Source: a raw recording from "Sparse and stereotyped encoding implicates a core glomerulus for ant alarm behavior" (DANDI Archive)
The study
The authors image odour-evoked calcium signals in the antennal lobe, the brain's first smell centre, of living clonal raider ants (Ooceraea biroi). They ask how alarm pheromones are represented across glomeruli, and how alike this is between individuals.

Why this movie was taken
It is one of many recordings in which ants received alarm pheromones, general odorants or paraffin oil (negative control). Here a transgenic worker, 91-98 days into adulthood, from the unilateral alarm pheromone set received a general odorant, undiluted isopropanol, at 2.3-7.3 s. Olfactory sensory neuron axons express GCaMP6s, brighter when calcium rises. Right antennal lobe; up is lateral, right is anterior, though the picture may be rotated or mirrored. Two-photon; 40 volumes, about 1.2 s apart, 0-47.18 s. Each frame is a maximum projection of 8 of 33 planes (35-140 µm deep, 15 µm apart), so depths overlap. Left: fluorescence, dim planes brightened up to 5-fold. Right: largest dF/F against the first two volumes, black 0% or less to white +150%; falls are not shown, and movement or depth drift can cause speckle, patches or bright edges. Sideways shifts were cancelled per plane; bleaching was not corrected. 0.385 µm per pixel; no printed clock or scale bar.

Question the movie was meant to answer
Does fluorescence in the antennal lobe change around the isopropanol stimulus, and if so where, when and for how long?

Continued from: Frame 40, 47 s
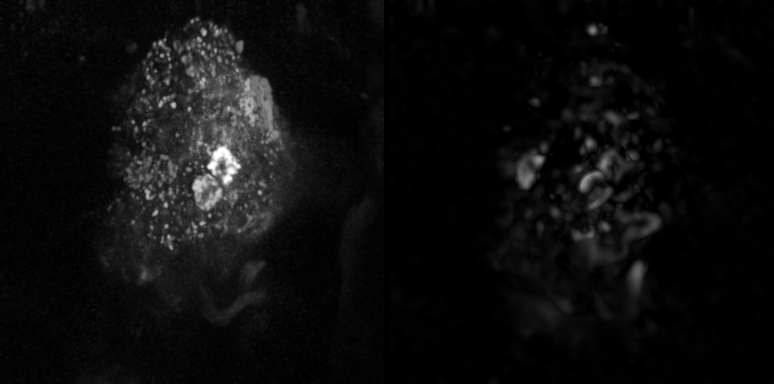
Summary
Olfactory sensory neurons carry odour information from the antenna to the antennal lobe, where axons sharing a receptor typically converge on one glomerulus. GCaMP6s reports calcium in these axons, the lobe's input. At 0-2 s the map was nearly dark. During isopropanol the lobe brightened broadly between 4 and 7 s, to about a fifth above rest, with some 60% of it above 20% dF/F. The strongest focus was an anterolateral band, with weaker sites at the posterolateral edge, posterior margin and anteromedial edge. The brightening held to about 13-15 s and faded to near rest by 27 s.

Local signals did not follow the odour as simply. The band dipped at 10 s, was brightest at 13 s, rebounded at 18 s and kept fluctuating. Edge-shaped rises came and went, sometimes alongside shape changes in a strand outside the lobe, most clearly at 19, 23, 34-36 and 42 s. Repeated tissue deformation, already under way as the stimulus began, probably explains much of this. The posterior-margin patch appeared at 6-7 s and remained at 47 s; only a compact spot beside it, peaking at 10 s, broke up.

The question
Partly answered. Fluorescence does change around the stimulus: a modest rise across most of the lobe starts at about 5 s, peaks at about 7-13 s and fades over the next 10-15 s. Later volumes with similar tissue positions are roughly 11-14% dimmer than those at 6-12 s, so movement alone does not easily explain it, and weak, widespread input is plausible. It is not proven: a shift at 28 s raised fluorescence by 9% without odour, and dF/F spread over half the lobe again at 44 s. High-concentration isopropanol evoked very broad responses in young but not old clonal raider ants [PMC11265976], so a broad response in this older worker would be unexpected, though here the odour was undiluted. The band is the best local candidate. In another recording of this ant, 4-methyl-3-hexanol filled a glomerulus at nearly that site to 270-290% dF/F, holding to about 16 s. The band's slow time course is therefore no objection, but its irregular shape and later rebounds leave it unproven. No strong glomerular activation appears. With a two-volume baseline, positive-only maps and movement, this recording cannot establish which glomeruli responded or for exactly how long.

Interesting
1. The posterior-margin patch began by 7 s and outlasted most swings elsewhere. It could be prolonged sensory calcium, local modulation or a lasting depth offset. Confidence that it persists is high, in its cause low. Paraffin-oil trials and a calcium-insensitive second fluorophore would separate these.

2. The anterolateral member of the central ring pair is some 30-40% brighter at 7, 19, 30 and 47 s than at 0-1 s, yet its dF/F is mostly thin outlines. Its terminals might hold raised calcium, or its rim may have shifted into the sampled planes. Confidence is low to moderate. Tracing it through all 33 planes, with a longer baseline, would test this.

3. The smooth anterior patch differs from the punctate lobe and stayed within a few per cent of its resting fluorescence while the lobe brightened, so the broad rise was not a general change in illumination. It may be an axon bundle or a distinct glomerulus; movement alters its detail, so confidence is low. Synaptic staining and tracing of antennal axons would tell.

